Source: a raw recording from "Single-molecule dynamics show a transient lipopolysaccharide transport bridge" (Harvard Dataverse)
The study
The authors film single dye-labelled subunits of the LPS transport machine (LptA, B, C, D or E), which carries LPS from inner to outer membrane, in bacteria inferred to be live Escherichia coli. The collection compares subunits, arabinose-induced LptC variants and LpxC inhibition with controls.

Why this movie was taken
It is one recording in an arabinose series labelled 0, 1, 5, 15 and 30 (concentrations unknown); this one is 15. Cells carry inducible LptC(G153R), a mutant with disrupted binding to LptA. Yellow to white is labelled LptC, anchored in the inner membrane (tag and dye unknown). Blue is one inverted phase-contrast still from about 46 s earlier, repeated in every frame, so it cannot show change and may be offset. TIRF lights only the coverslip side of each cell. 150 frames, 0.10 s apart, 0 to 15.2 s, the start of a 51 s recording; no stimulus during it. Crop 30.7 µm wide, 0.080 µm per pixel, smoothed, background-subtracted, fixed contrast, no bleach or drift correction. Spots can vanish by bleaching, blinking or leaving the lit zone; some may be dye on the glass. "43min" in the file name is unexplained.

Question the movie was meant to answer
How do labelled LptC molecules behave in cells induced to make LptC(G153R), compared with other doses and the uninduced control?

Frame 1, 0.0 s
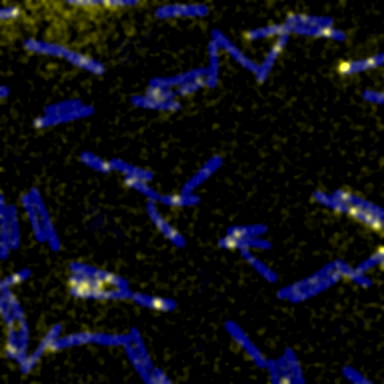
These rod-shaped cells, presumably live *E. coli*, supply their outer membrane with LPS through a protein bridge. From other work, the inner-membrane ABC transporter LptB2FG uses ATP to extract LPS, which passes through the periplasmic domain of LptC onto LptA and then to LptDE, which inserts it into the outer leaflet. LptC has a single membrane helix, so an LptC outside a bridge should diffuse in the inner membrane, while one joined through LptA to LptDE should be nearly held in place. LptC(G153R) binds LptA poorly. If it still occupies the transporter, it could leave complexes unbridged, and the movie can test this through how long LptC stays put.

At this dose, labelled LptC is sparse and uneven: many cells show none or one or two compact spots, while a side-by-side group shows a dense patch. Spots occur along cell bodies as well as near ends, so there is no obvious exclusive polar site. Compact spots could be slow or bridged LptC, and the fainter haze in some cells could be faster or out-of-focus molecules, but one frame cannot show mobility. The very bright spot at one cell tip may be several molecules or dye on the glass. Whether the label marks mutant or normal LptC is not stated.

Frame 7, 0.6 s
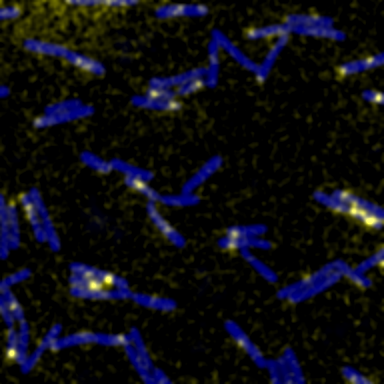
LptC appears to be in mixed states: some signal holds its place while other signal shifts or vanishes within a few frames. In the side-by-side pair with several bright spots, one mid-body spot keeps its position to within about 0.1 µm for at least 0.5 s, while signal nearer the other end merges and re-forms frame by frame. A held spot could be LptC in a bridge to the outer membrane, but this one sits at the top of the displayed brightness in every frame, so it may hold several molecules or be dye stuck to the glass. Uninduced recordings contain equally fixed, lasting spots, some clearly outside cells, so this spot alone cannot show that anchoring survives the mutant.

In the branched chain of cells, LptC signal seems to shift about 0.7 µm along its cell by 0.6 s, but two spots roughly 0.6 µm apart are present together from 0.3 to 0.5 s and then give way to one between them. Two nearby molecules explain this better than one diffusing LptC. Spots in two other cells fade within 0.2 to 0.4 s, through bleaching, blinking, or diffusion out of the lit zone or into blur.

The very bright cell-tip spot drops abruptly by 0.2 s but persists dimmer, favouring several emitters there; dye on the glass is not excluded.

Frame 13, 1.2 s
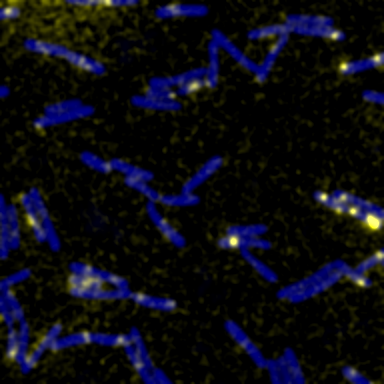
Some LptC signal stays in place for over a second while other signal keeps moving. The mid-body spot in the bright side-by-side pair keeps its place in every frame, extending its hold to about 1.1 s. That is weak evidence for a bridge: the spot has not dimmed clearly, and dye on the glass would behave the same. Confinement alone is not decisive either, since in other work the inner-membrane protein TonB, free of any lasting outer-membrane link, stayed within about 0.27 µm [PMC5147803]. Another LptC spot, near the tip of a cell in the neighbouring chain, becomes clear at 0.8 s and stays within about 0.1 µm through 1.2 s. Its appearance could reflect capture or dye recovery.

At one end of the bright pair, neighbouring spots come together and brighten by 1.2 s. Overlapping mobile LptC molecules explain this more easily than assembly of a new complex. In the dense group, two compact spots dissolve within 0.1 to 0.2 s into changing haze, fitting crowded, mobile LptC. Without the uninduced control, neither state can be attributed to LptC(G153R).

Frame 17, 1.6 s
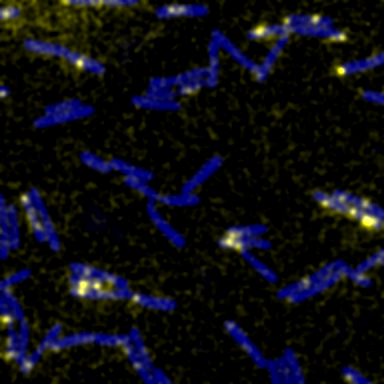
LptC signal still splits into held and mobile states, and the contrast is clear within one pair of cells. In the bright pair, the mid-body spot stays put in every frame, extending its hold to about 1.5 s, while LptC toward the far end smears, splits and regroups around it. The field itself is therefore not drifting, so the regrouping is real LptC movement or exchange. The hold could be a bridge, another slow complex, or dye on the glass.

In the small cluster near mid-field, a compact LptC spot persists through 1.4 s, then spreads into broad signal by 1.6 s. This could be a molecule released from a slow complex, as weakened LptA binding would predict, but several overlapping mobile molecules would look the same.

One cell-tip spot disappears at 1.4 s and returns, bright, by 1.6 s, so disappearance here does not mean permanent bleaching; blinking or movement around the curved pole could explain it. New spots also light up within about 0.2 s in the upper chain, too fast to reflect new LptC synthesis.

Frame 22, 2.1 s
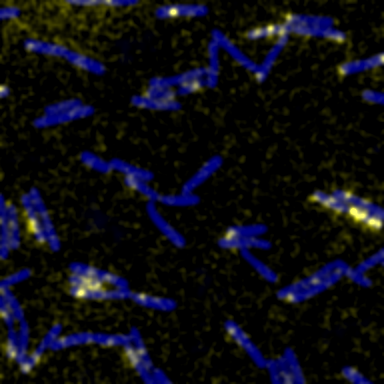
Nearby LptC signals again differ in mobility, most clearly within the bright pair. Its mid-body spot stays in place through 2.1 s, extending its hold to about 2 s, though from 1.9 s neighbouring signal crowds it, so an exchange of molecules could now go unnoticed. Over the same time, the larger patch at the far end breaks by 1.9 s into a row of smaller spots along the cell edge. That supports overlapping mobile LptC there, while the held spot could be bridged LptC, another slow complex or dye on the glass.

The small mid-field cluster weakens the earlier idea of one molecule released from a complex: its broad signal resolves into several compact spots by 1.7 to 1.8 s, so several molecules were probably present. The brightest is gone between 1.9 and 2.0 s, too abruptly to tell bleaching from rapid escape.

The returned cell-tip spot dims between 1.7 and 1.8 s but stays at the pole, more like loss of an emitter than LptC moving away along the cell.

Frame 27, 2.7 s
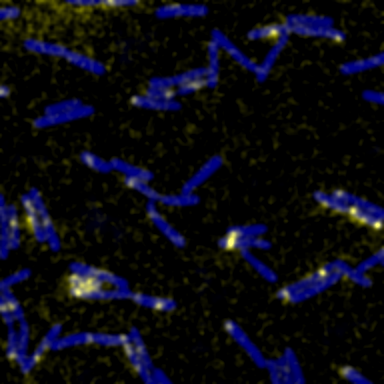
LptC continues to split between held and mobile states, and the bright pair now shows several signals holding at once. After some rearrangement at 2.2 to 2.3 s, three spots 0.9 to 1.3 µm apart keep almost the same spacing along one cell from 2.4 to 2.7 s. The mid-body spot among them brings its hold to about 2.6 s without losing brightness, unlike its neighbour, which dims and shifts by about 0.2 µm by 2.7 s. The neighbour behaves as a labelled LptC in a slow complex might, whereas the unfading mid-body spot is the one most easily mistaken for LptC if it is dye on the glass.

In the pair below, LptC seems to move about 1 µm along the cell, but at 2.4 and 2.6 s two molecules are present together. One then vanishes as the other brightens, so this is better read as a swap than a single diffusive jump.

In the small mid-field cluster, a weak spot brightens sharply at 2.4 s and stays for about 0.2 s before elongating, probably as a second LptC comes alongside. Dye recovery or arrival and capture could each explain the brightening.

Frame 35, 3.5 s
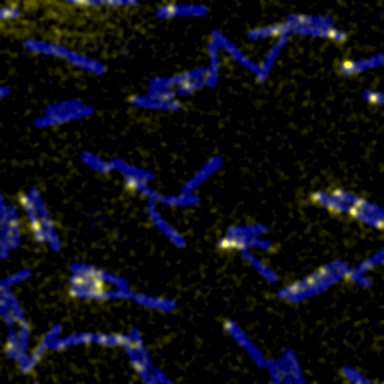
LptC is still both held and mobile, with the dense group showing the fastest turnover. There, a very bright spot forms by 3.0 s and brightens in place through 3.2 s, then is gone by 3.4 s, leaving dim haze from which several spots re-form by 3.5 s. Spots elsewhere stay compact at 3.4 s, so a general loss of focus is unlikely. Brief overlap of several LptC molecules, or one unusually bright dye, is likelier than a bridge being built and dismantled this fast.

The bright pair's mid-body spot survives, bringing its hold to about 3.4 s, though it merges with neighbouring signal near 3.1 s. In the thin cell beside the dense group, another LptC stays in place from 2.7 to 3.4 s despite dimming, then disappears. The thin-cell spot, which does go dark, is the better example of a labelled LptC held in a bridge or other slow complex; the mid-body spot could equally be dye on the glass.

Two LptC spots, one in a cell near the upper edge and one near a pole at the right margin, appear by 3.2 s and hold through 3.5 s. Capture and dye recovery remain indistinguishable.

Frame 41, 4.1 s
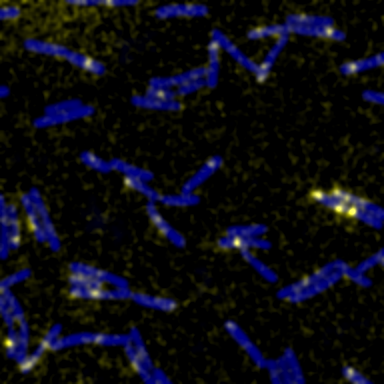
Some LptC signal stays fixed while nearby molecules move or vanish, and the bright pair proves to hold two fixed sites. The mid-body spot varies by only about 0.1 µm, bringing its hold to about 4 s. About 1.2 µm along the same cell, a fainter spot that has kept its place since the first frame brightens two- to threefold by 3.9 to 4.1 s. The brightening could be a second LptC arriving, dye fluctuation or overlap with a passing molecule, but it is not the start of the hold. Two sites that neither move nor fade could be long-lived slow complexes or dye on the glass beneath the cell.

In the small mid-field cluster, the inner LptC shifts by several tenths of a micrometre, then settles from 3.9 s. The nearby end spot is lost between 3.8 and 3.9 s. Diffusion followed by capture is possible, but an exchange of identities is equally plausible.

In the branched chain, one LptC spot dims without moving for 0.6 s, favouring dye loss over escape.

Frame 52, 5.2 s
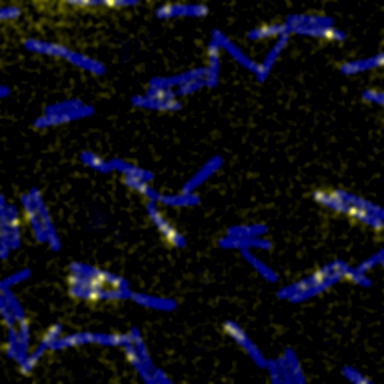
LptC signals held for about a second now appear in more than one group of cells, though not all are single molecules. In the upper chain, one LptC stays within about 0.2 µm from 4.1 to 5.2 s, which fits a bridge or other slow complex. Near a cell end in the upper right group, brightness instead passes between two sites about 0.7 µm apart from 4.3 to 4.7 s before one spot settles from 4.8 s. Two LptC molecules trading brightness explain this better than one anchored molecule. The bright pair's mid-body spot stays in place, bringing its hold to about 5.1 s without fading.

In the small mid-field cluster, LptC shifts about 0.7 µm toward the cell end between 4.1 and 5.0 s in steps of about 0.2 µm or less, then is lost. This weakens the earlier diffusion-then-capture reading; slow movement of one LptC fits better than a swap.

In the dense group, a lower-edge spot dims at 4.5 s but brightens again at almost the same place by 4.7 s. A blinking or multi-dye slow complex is therefore possible even there, besides chance overlap of mobile LptC.

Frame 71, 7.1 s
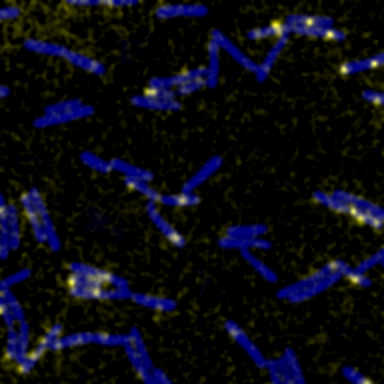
The small mid-field cluster goes completely dark: after its last LptC is lost near 5.1 s, no spot rises above background there through 7.1 s. Neighbouring cells still show sharp spots, so its labelled LptC has bleached, entered a dark state or left the lit zone. The bright pair's mid-body spot stays in place to 7.1 s, an occupancy of about 7 s, which fits a lasting slow complex, a reoccupied site or dye on the glass.

In the upper chain, LptC gives the clearest view so far of movement. The spot that fades at 5.7 to 5.8 s reappears at the same place by 5.9 s, then travels about 0.7 µm by 6.9 s in steps of about 0.2 µm or less. Slow diffusion after release from a complex would look like this, though the dark gap leaves its identity uncertain. The spot near the upper-right cell end is lost by 5.8 s, then signal returns within several tenths of a micrometre.

In the lower-left chain, LptC appears by 5.5 s, stays within about 0.3 µm until 6.1 s, then dims and is gone by 6.8 s. In the dense group, LptC rearranges too often to follow single molecules. Neither lifetime can be assigned to G153R without controls.

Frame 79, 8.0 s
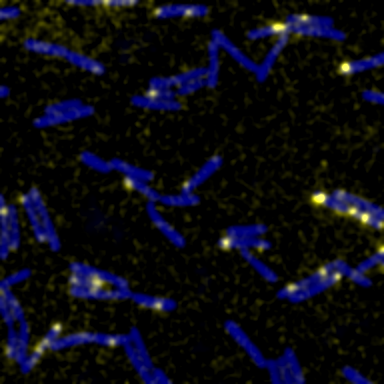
LptC lights up again in the small mid-field cluster after about two seconds of darkness: faint signal shows from about 7.4 s and a compact tip spot is bright by 8.0 s. New synthesis and labelling cannot act this fast, so dye recovered or labelled LptC moved in from the unlit side of the cell. A dark cell here is therefore not one without labelled LptC.

At one pole of the bright pair, LptC signal rises from faint at 7.1 s, spreads into several neighbouring spots by 7.5 s, then becomes one compact, very bright spot by 7.9 s. Several molecules probably converge or overlap there; this is not by itself evidence that a bridge was assembled. The mid-body spot of that pair stays put throughout, bringing its hold to about 7.9 s.

In the dense group, a bright LptC spot forms by 7.4 s and stays nearly in place through 7.9 s, then dims without visibly moving. The earlier picture of crowded, mobile protein is therefore incomplete: some LptC there is probably slow, and its dimming favours dye loss over escape.

Elsewhere, the branched chain's near-pole spot fades between 7.2 and 7.5 s, with bleaching and release indistinguishable.

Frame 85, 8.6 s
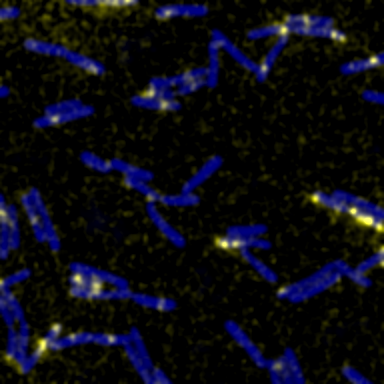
LptC remains partly held and partly mobile, with new evidence that a bright, stationary spot can contain several molecules. In the small mid-field cluster, the LptC spot at the cell end stays compact through 8.4 s, then separates into neighbouring spots by 8.5 to 8.6 s. Release of one bridged LptC would leave a single moving spot, so dispersal or unmasking of several molecules fits better.

In the bright pair, the mid-body spot brings its hold to about 8.5 s. The polar spot also stays put, dimming by 8.3 s and recovering by 8.4 s, so the LptC gathered there is more than a momentary overlap, though blinking or exchange remains possible.

Near the upper right margin, a bright polar LptC spot fades by 8.2 s and another is seen about 2 µm along the cell. Signal at both places at 8.3 s favours two molecules over one fast jump. In the pair below the bright one, two spots fade into haze by 8.3 s, through bleaching or escape.

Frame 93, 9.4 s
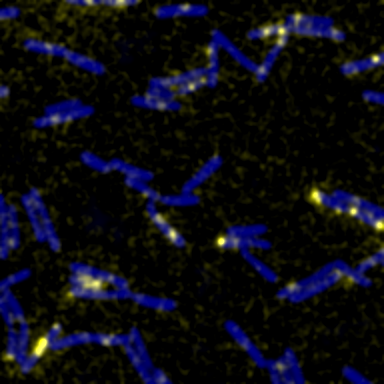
LptC still splits into fixed and mobile signal, and the clearest contrast is again inside one cell. In the bright pair, the mid-body spot stays fixed, bringing its hold to about 9.3 s, while the brighter LptC patch beside it collapses between 8.7 and 8.9 s and is gone by 9.1 s. Bleaching or dispersal could remove the patch, but the mid-body spot outlasts it, so its hold does not depend on that crowding. This fits a lasting slow complex, a reoccupied site or dye on the glass.

In the small mid-field cluster, the separated spots give way by 8.9 s to one bright tip spot that stays nearly in place to 9.4 s. A weaker inner LptC holds about 1 µm away until it dims. Regrouping of several molecules at the tip is therefore as plausible as the dispersal suggested earlier.

In the lower-left chain, LptC gathers into a very bright patch by 9.1 s that stays to 9.4 s and is at times elongated along the cell, so several slow or confined molecules probably overlap there. In the branched chain's lower arm, LptC appears by 9.0 to 9.1 s, smears along the cell at 9.3 s and resolves into two spots at 9.4 s, as expected for mobile, probably multiple, molecules.

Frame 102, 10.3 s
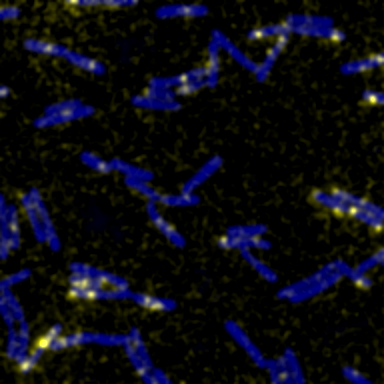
LptC remains split between held and mobile molecules, and this interval shows cell-end sites that dim and refill in place. In the bright pair, the mid-body spot stays fixed, bringing its hold to about 10.2 s. That pair's polar LptC fades at 9.6 to 9.7 s, returns bright at the same pole from 9.8 to 10.2 s, then dims again. The small cluster's tip spot also fades and recovers by 10.0 s. The steady mid-body spot argues against general defocus, leaving blinking or exchange of LptC at these poles. Neither polar signal is a clean single-bridge lifetime.

The bright LptC patch in the lower-left chain persists to 10.3 s, now for over a second, while its centre wanders by a few tenths of a micrometre and it sometimes stretches along the cell. That is confined LptC, probably several molecules, rather than one rigid bridge.

In the branched chain's lower arm, the inner of two LptC spots brightens as the outer one dims, then smears by 9.8 s and fades, which suggests a swap followed by movement or overlap.

Near the right margin, LptC appears by 9.7 s and holds for about 0.6 s, despite brief elongation. Capture or dye recovery could explain its arrival.

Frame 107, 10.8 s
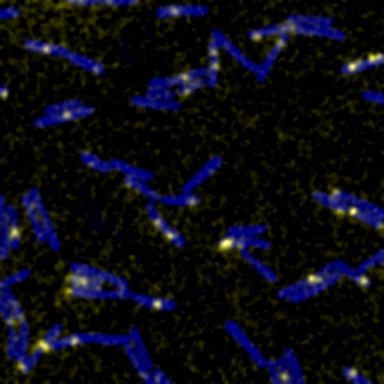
LptC stays divided between held and mobile states. In the bright pair, the mid-body spot brings its hold to about 10.7 s while signal at the nearby pole fades, so a lasting slow complex, a reoccupied site or dye on the glass still fits. The right-margin LptC proves shorter-lived: it stays near its pole through 10.6 s, then is lost by 10.7 s without visible travel, through bleaching, blinking or fast escape.

In the branched chain's lower arm, signal seems to move about 1.5 µm outward after 10.6 s, but both sites are occupied at 10.5 s and again at 10.8 s, so two molecules trading brightness explain it better than one jump.

In the thin cell beside the dense group, diffuse LptC gives way to one compact spot by 10.7 s that holds to 10.8 s. A mobile molecule may have slowed or been captured, as when LptC joins a bridge, but 0.1 s is too brief to exclude dye recovery or chance overlap.

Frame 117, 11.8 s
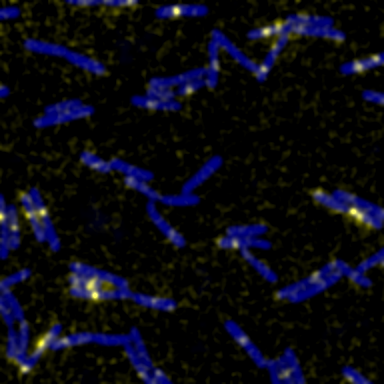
LptC stays divided between held and mobile molecules, and a slower state appears again within the dense group. There, LptC at the lower edge brightens sharply by 11.1 s and stays within about 0.3 µm through 11.8 s, while a second bright signal arises about 1 µm away by 11.5 s. The lower molecule fits a slow complex, perhaps a bridge, though exchange within this crowd could hide turnover. The bright pair's mid-body spot brings its hold to about 11.7 s, despite neighbouring signal merging with it.

The compact LptC in the thin cell beside the dense group, which I offered as possible capture, smears by 11.1 s and fades, so at most it was brief.

In the side-by-side pair above the dense group, signal lights up by 11.5 s and resolves into spots in both cells by 11.8 s. LptC cannot cross between separate membranes, so these are different molecules, revealed by dye recovery or entry into the lit zone.

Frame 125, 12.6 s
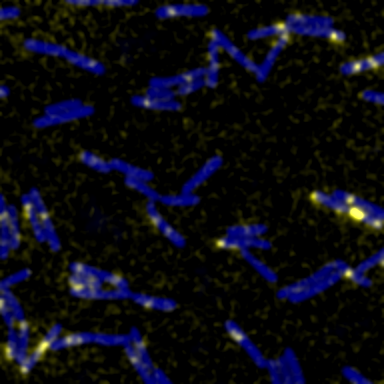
LptC remains split between held and mobile molecules, and more brief holds appear. In the thin cell beside the dense group, LptC becomes compact by 11.9 s, shifts about 0.4 µm, then settles from 12.2 to 12.5 s before dimming. Such slowing could be joining a bridge, but capture is no better established than before. In the upper right group, LptC at a cell end brightens by 12.0 s and stays within about 0.3 µm to 12.6 s.

The dense group's lower-edge LptC gives way to haze by 12.1 s, limiting that hold to about 0.8 s. Bleaching, escape or exchange could end it.

In the small mid-field cluster, the LptC inward of the tip dims by 12.4 s as signal rises at the tip about 1.1 µm away; both are lit at 12.6 s, favouring a swap over travel. The bright pair's mid-body site reaches about 12.5 s, and the strong brightening beside it is a second signal: from 12.2 s a separate LptC spot lies about 0.6 µm along the cell and then merges with it. The fixed site has gained a neighbour rather than changed itself.

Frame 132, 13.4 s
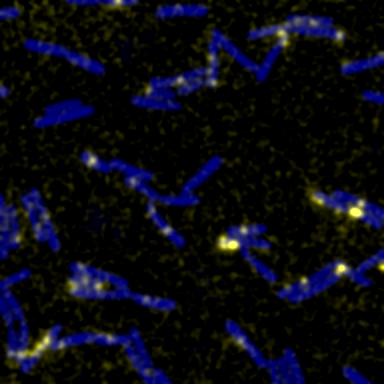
LptC remains split between held and mobile molecules, and the longest-held site again shows a neighbour within about half a micrometre. In the bright pair, the mid-body signal stays in place to 13.4 s, bringing its hold to about 13.3 s, but at 13.3 s it resolves into two spots roughly 0.5 µm apart along the cell before merging again. One lies exactly where the fixed spot has always been, so the other is better read as LptC visiting or held beside it. The brightness of the merged patch is therefore no guide to how many LptC molecules occupy the fixed site.

In the small mid-field cluster, a brighter LptC lights up just inward of the tip by 13.1 s while tip signal persists, and both are bright at 13.4 s. This is added LptC or dye recovery, not inward travel.

In the pair below, LptC seems to shift about 0.7 µm, but both sites are occupied at 13.1 s, suggesting a swap; the inner spot then holds. The upper-right cell-end LptC stays within about 0.3 µm, extending that hold to about 1.3 s.

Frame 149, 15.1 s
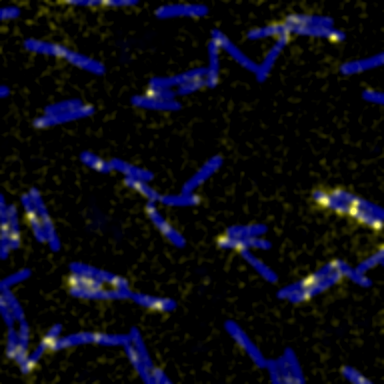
LptC remains split between held and mobile molecules to the end of this excerpt. The bright pair's mid-body spot stays fixed, bringing its hold to about 15 s with no net loss of brightness while in-cell LptC signal has fallen by about a fifth. Such an unfading spot cannot be read as one bridge lasting 15 s; several slow LptC molecules or dye on the glass are likelier. The second spot beside it at 14.5 and 15.1 s lies across the cell's width, at or over the border with its neighbour, so it may belong to the other cell. Farther along the first cell, LptC appears by 14.0 s and stays within about 0.3 µm despite dimming, probably another slow complex.

In the small mid-field cluster, merged signal at 13.7 s separates into two spots. The tip LptC flickers in place while the inner one creeps about 0.4 µm away, as loosely confined rather than rigidly anchored protein might.

The upper-right cell-end LptC nearly fades at 13.5 s and is lost at 14.1 s. Bright signal returns by 14.4 s up to 0.7 µm inward, so this is renewed occupancy, not one 3 s hold. Partial LptA binding by G153R could allow this mixture, as could normal LptC.

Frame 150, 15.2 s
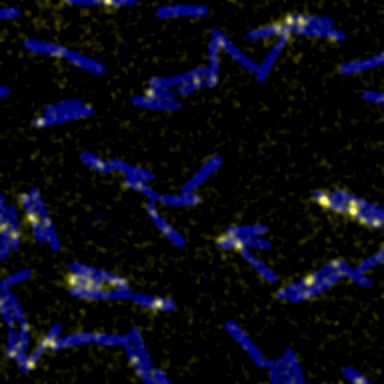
Over this single 0.1 s step, most LptC keeps its place while brightness changes, so little of the machinery's organisation has altered. In the bright pair, the fixed mid-body spot and the second LptC spot beside it keep nearly the same positions, still about 0.6 µm apart. The pair of spots lies across the cells rather than along one, so the second is probably LptC in the neighbouring cell's membrane, and it need not share a complex with the first. LptC farther along that cell dims without moving, as dye loss would cause.

In the upper right group, the cell-end LptC dims sharply in place, to a faint remnant, as two spots brighten about 3 to 4 µm away. A membrane protein could hardly diffuse that far in 0.1 s, so these are different molecules. In the pair below the bright one, an elongated spot becomes compact, probably because one of two overlapping LptC molecules moved or went dark, rather than through a new bridge forming.

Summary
LptC sits in the inner membrane and passes LPS from LptB2FG to LptA, which bridges to LptDE in the outer membrane. From other work, bridged LptC should be nearly immobile and unbridged LptC should diffuse, although even a free inner-membrane protein such as TonB can stay within about 0.27 µm [PMC5147803]. Throughout 0 to 15.2 s, with no stimulus, the cells showed both brief holds and movement, while in-cell signal fell by about a fifth, as bleaching would cause.

Two spots in the bright side-by-side pair, one mid-body and a fainter one 1.2 µm away, stayed fixed from the first frame to the last without net fading. Similar lasting spots occur outside cells in the uninduced recordings, so these may be dye on the glass and should not count as bridge lifetimes. Other holds mostly lasted 0.5 to about 1.5 s and ended in dimming, loss or exchange. One LptC in the upper chain crept about 0.7 µm between 5.9 and 6.9 s. Elsewhere LptC smeared and regrouped within 0.1 to 0.3 s, especially in the dense group. Many apparent jumps were probably swaps, because both sites were lit at once. No bridge was seen forming or breaking.

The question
The movie answers this partly. At this dose some LptC holds for about half a second to a second (thin cell, 2.6 to 3.4 s; upper chain, 4.1 to 5.2 s), while other LptC turns over faster. Leaving out the fixed spots, about half of bright in-cell spots have a successor within 0.2 µm after 0.1 s, a quarter after 0.3 s and a tenth after 1 s, against about 6% by chance. Two recordings of uninduced cells give nearly the same figures (about a half, 28 to 29% and 12 to 13%), as do another at dose 15 and one at dose 5. No mobility change with dose is therefore resolved by this coarse measure. It is not proof of no effect: the crops are few, bleaching and blinking also shorten persistence, and very fast LptC blurs. It is also not stated whether the label marks G153R or normal LptC, so no effect can be assigned to the mutant.

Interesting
1. LptC returned to the same place. In the thin cell beside the dense group, 35 of 122 detected spots fell in one 0.3 µm stretch, about three times an even spread, despite dark gaps between. This could be a stable transporter site with exchanging subunits, or one blinking dye. The recurrence is fairly sure, the cause is not. Two-colour LptC and LptD tracking, with fixed cells as a blinking control, would help.

2. The small mid-field cluster lost all visible LptC from about 5.2 to 7.4 s, then became bright again by 8.0 s. Dye recovery or LptC entering from the unlit side could explain it. The gap is clear, its cause is not. Full-depth imaging and a fixed-cell blinking control would separate these.

3. Bright polar LptC came and went in place, as at the right-margin cell tip (present at 0.0 and 8.0 s, absent at 2.7 and 15.2 s) and the bright pair's pole. Poles could collect LptC, or curvature could shape how it enters the lit zone. I am unsure. An unrelated inner-membrane protein would test this.

4. LptC signal differed strongly between cells at the same dose. Uneven expression is possible, since arabinose uptake adds to cell-to-cell diversity [PMC3711423], but labelling or a few clustered cells could explain it. Confidence is low. Measuring total LptC and induction in each cell alongside mobility would test it.

